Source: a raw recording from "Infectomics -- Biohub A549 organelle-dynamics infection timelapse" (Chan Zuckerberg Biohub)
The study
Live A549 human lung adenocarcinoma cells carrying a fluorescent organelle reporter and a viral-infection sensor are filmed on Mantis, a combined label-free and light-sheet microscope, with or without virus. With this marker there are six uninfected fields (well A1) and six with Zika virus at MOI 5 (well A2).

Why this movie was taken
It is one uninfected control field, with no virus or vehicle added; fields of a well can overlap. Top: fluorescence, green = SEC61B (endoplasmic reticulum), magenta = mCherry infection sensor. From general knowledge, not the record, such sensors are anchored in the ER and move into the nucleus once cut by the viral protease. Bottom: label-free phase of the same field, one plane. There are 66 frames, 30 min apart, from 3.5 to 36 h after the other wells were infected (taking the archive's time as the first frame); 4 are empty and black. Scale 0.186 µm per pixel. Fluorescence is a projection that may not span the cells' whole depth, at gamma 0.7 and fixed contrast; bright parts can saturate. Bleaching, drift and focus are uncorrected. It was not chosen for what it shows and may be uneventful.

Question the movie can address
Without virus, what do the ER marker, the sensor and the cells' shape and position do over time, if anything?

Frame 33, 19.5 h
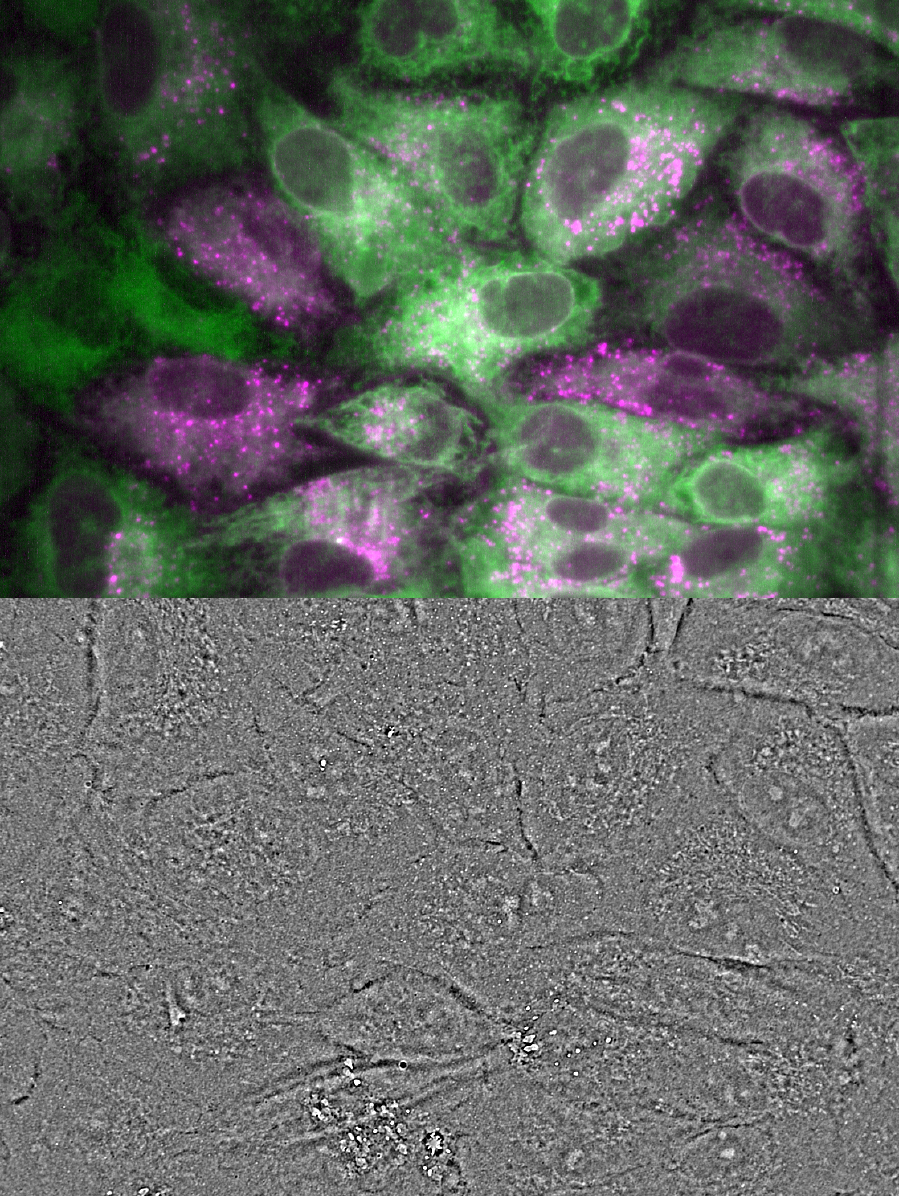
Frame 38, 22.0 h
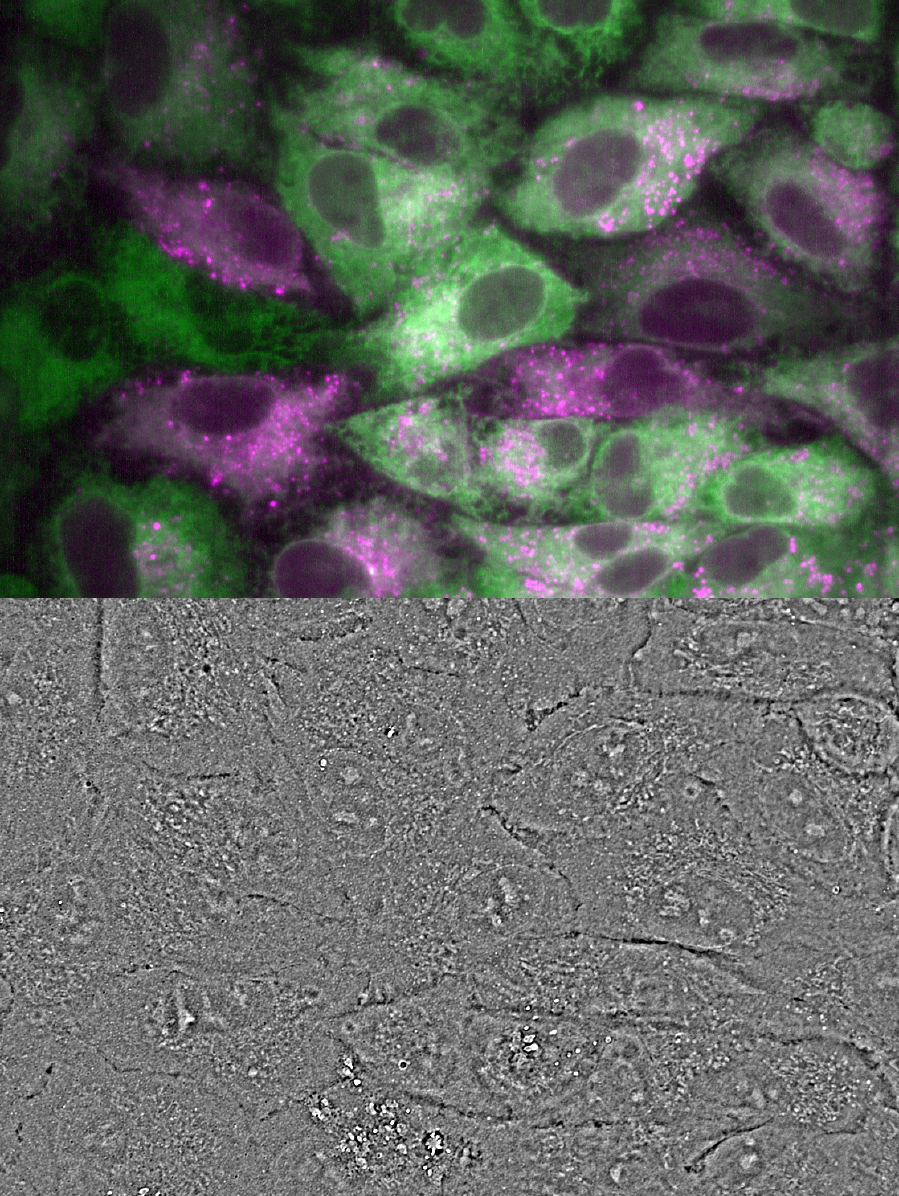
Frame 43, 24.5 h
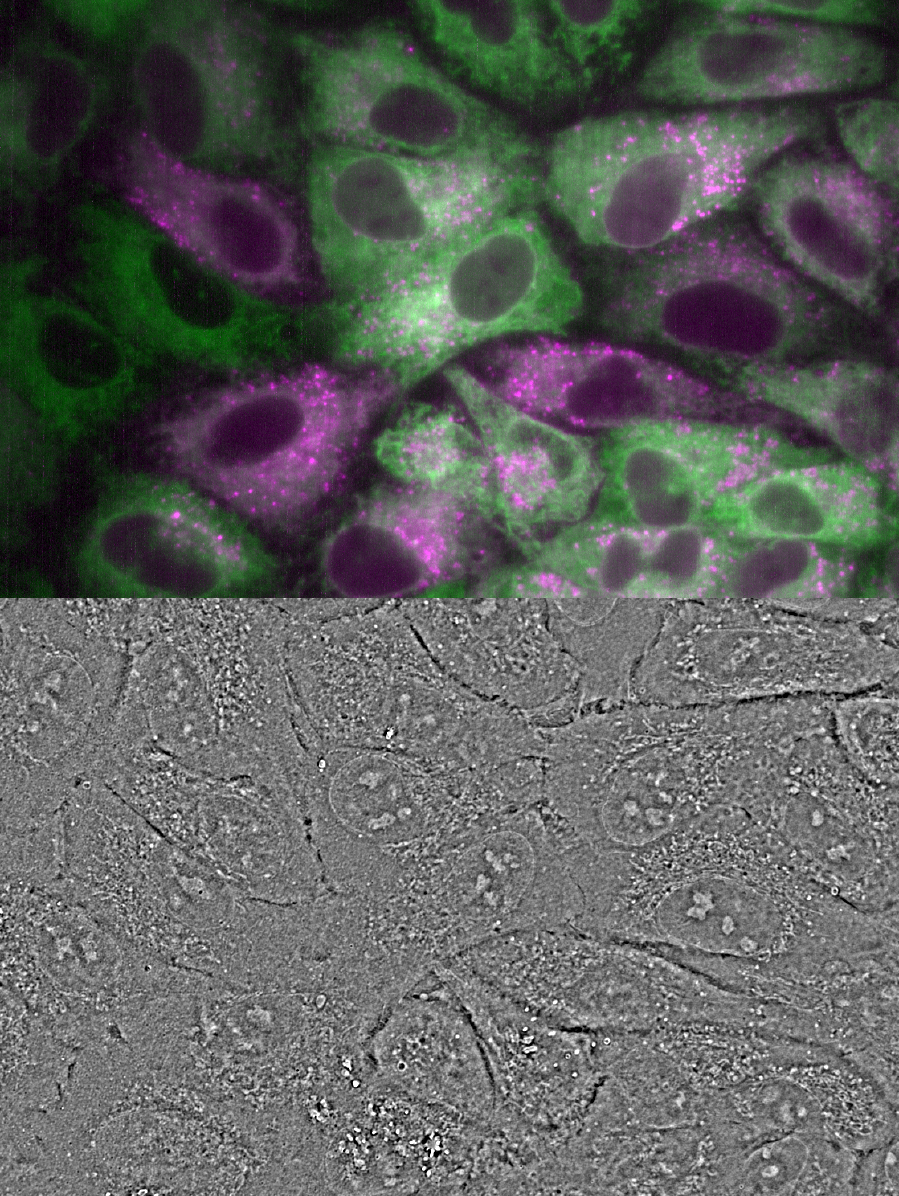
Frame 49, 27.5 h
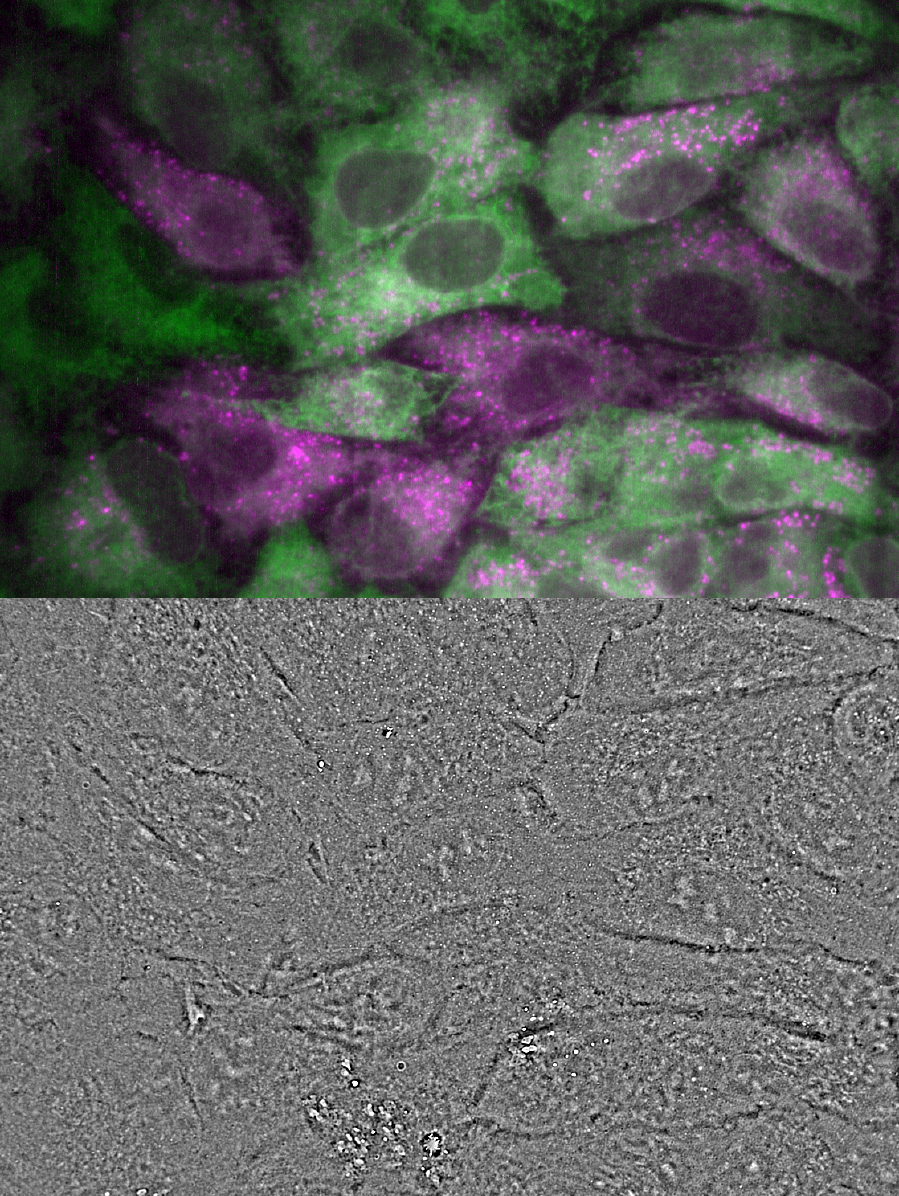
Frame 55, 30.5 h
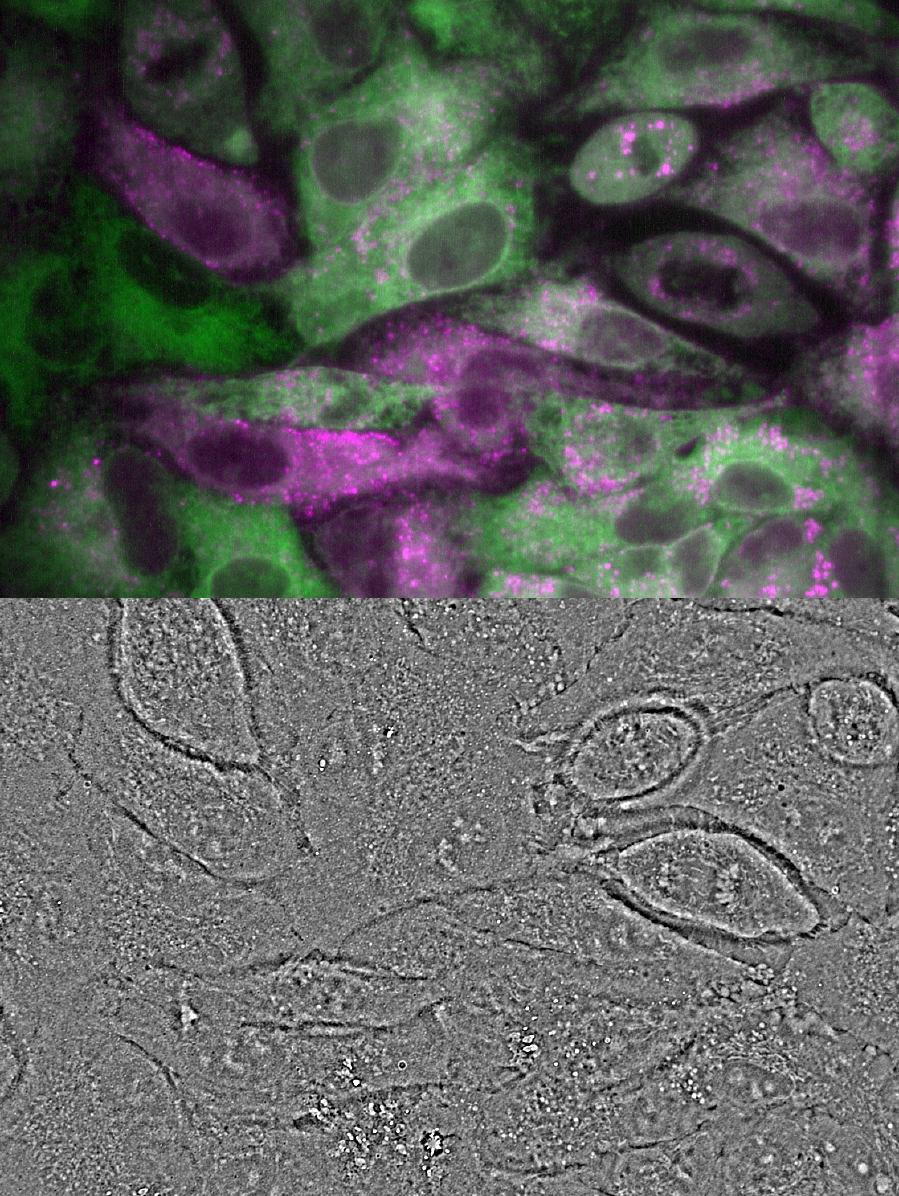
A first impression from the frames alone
A small rounded cell seems to stay round for about 10 h. Seen: a small body with a phase ring sits at this edge at 21-23 h and again in sampled frames through 31 h, with a small SEC61B-positive body at the same place. Other rounded cells in this field flattened or divided within about 0.5-2 h, or a few hours for the slowest daughter. The notes mention it once as a possible new daughter and do not follow it. Inference: mitotic arrest, a daughter that cannot spread, a cell sitting on or engulfed by a neighbour, or slow death. It may also be several cells passing through in turn.

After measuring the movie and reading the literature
A newborn cell stays compact for ten hours
In an uninfected layer of lung cancer cells, one cell, apparently just born by division, stayed a small compact body between its neighbours for about ten hours and then stretched out with a visible nucleus, while cells from eight other divisions in the same field flattened much sooner.

Not shown first: the cleavage lay at the field edge, there is no z-stack, DNA or adhesion marker, the sister left the field, and no other field overlaps. The cause is therefore untested, and a comparison run for this report weakens the crowding explanation.

What is seen is one cell. A large spread cell occupies the right edge until 20.0 h, retracts at 20.5 h, and at 21.0-21.5 h is replaced by two ringed bodies, most simply a division. The upper body stays in the same notch in every readable frame to 31 h. It moves partly off the field at times but is never visibly replaced. In the only two uncut frames, 22.0 and 29.5 h, it measures 130 and 126 µm2. It enlarges at 30.0-31.0 h, elongates from 31.5 h, and by 33-34 h is a tapered cell with nucleus and nucleoli.

That ending argues against mitotic arrest and death. True metaphase cells here show a cleared centre and ring of ER, which this cell lacks. Engulfment is unlikely, without vacuole or crescent host nucleus, but one phase plane cannot say whether it lay partly over a neighbour. The fluorescence projection could hide its nucleus for those hours; it could not produce the phase ring, its persistence or the final spreading. Half-hour sampling could miss a brief flattening, and the sampled stills that raised the finding were replaced by every frame.

It is unusual for this field. Of eight other divisions examined, seven lost the phase ring about 0.5-1.5 h after daughters appeared, and the slowest daughter took about 2.5 h. One of nine divisions thus gave a 10 h delay. Lack of room remains slightly preferred (about 40%), since two nearby cells rounded at 30.0-30.5 h just as this one enlarged. Against it, other daughters spread promptly in the same crowded field, the parent had been widely spread there, and the adjacent cell did not divide. A fault in this one daughter is nearly as likely.

No proven repeat was found. Two of four other uninfected fields, from the same well, hold long-lived compact cells, but one shrank without dividing and the other's birth is unknown. These warn that our cell might also not be a fresh daughter.

No paper accompanies the data. The nearest opened work measures respreading over minutes; others cover mitotic confinement and Rap1-dependent spreading and entosis. What is left as new is one long delay with recovery. Its use is as a caution: a round cell in this assay need not be mitotic, dying or infected.

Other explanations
1. Several cells in turn: about 8%. Against: no replacement in any readable frame. For: partly off-field at frames 42-49.
2. Mitotic arrest: about 3%. Against: no chromosome bar or cleared ring as in true metaphase cells (a check frame 55), and it spreads without dividing. For: no nucleus is clear for 10 h, though the projection could hide it.
3. Slow death: below 3%. Against: later spreading with nucleoli.
4. Lying on, or partly engulfed by, a neighbour and later released: about 8%. For: no clear nucleus, double phase contour at frames 46-48. Against: no vacuole or crescent host nucleus; usually a dark gap from the neighbour. Needs a z-stack.
5. Adhesion or spreading fault in this daughter: about 30% as the cause of the delay. For: the other daughters nearby spread soon. Against: it spreads in the end.
6. Not a daughter but an older cell that moved in or shrank, as in field 002001: about 10-15%.

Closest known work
Nearest opened: PMC7614879 (passages read): MCF10A-line cells respread after division, with area changes measured within 10 min of anaphase, re-occupying the mother's footprint. Same: the rate of post-mitotic respreading varies. Differs: minutes, Ras-induced, mostly isolated cells. Left as new: only the length of one delay, about 10 h, with recovery.
PMC4696517 (passages read): MDCK cells confined by micropillars escape to divide and daughters return. Differs: no long-lived compact daughter in the passages read.
PMC5505699 (passages read): mitosis can drive entosis, and dominant-negative Rap1 reduces post-mitotic spreading. Differs: internalised cells; none shown here.
PMC6131553 (passages read): asymmetric divisions in confluent keratinocytes, about PML bodies and lysosomes, not spreading.
PMC10104879 (search result only): weakened integrin adhesion in mitosis; not opened.

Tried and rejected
Overlapping field sought: none. Phase matches at zero offset are dirt fixed in the optics.
Automatic outlines in 000001 and 002001 were wrong in most frames and are not used.
Edge-cut watershed areas are not used for constancy.
Division at 14.5-15.5 h as a second case: one daughter shows a nucleus and spreading ER by 18 h, about 2.5 h, so not a repeat.
002001 cell: shrinks from a spread state without dividing. 002000 cell: birth not established.
Crowding as a sufficient cause: weakened by the comparison of other divisions.

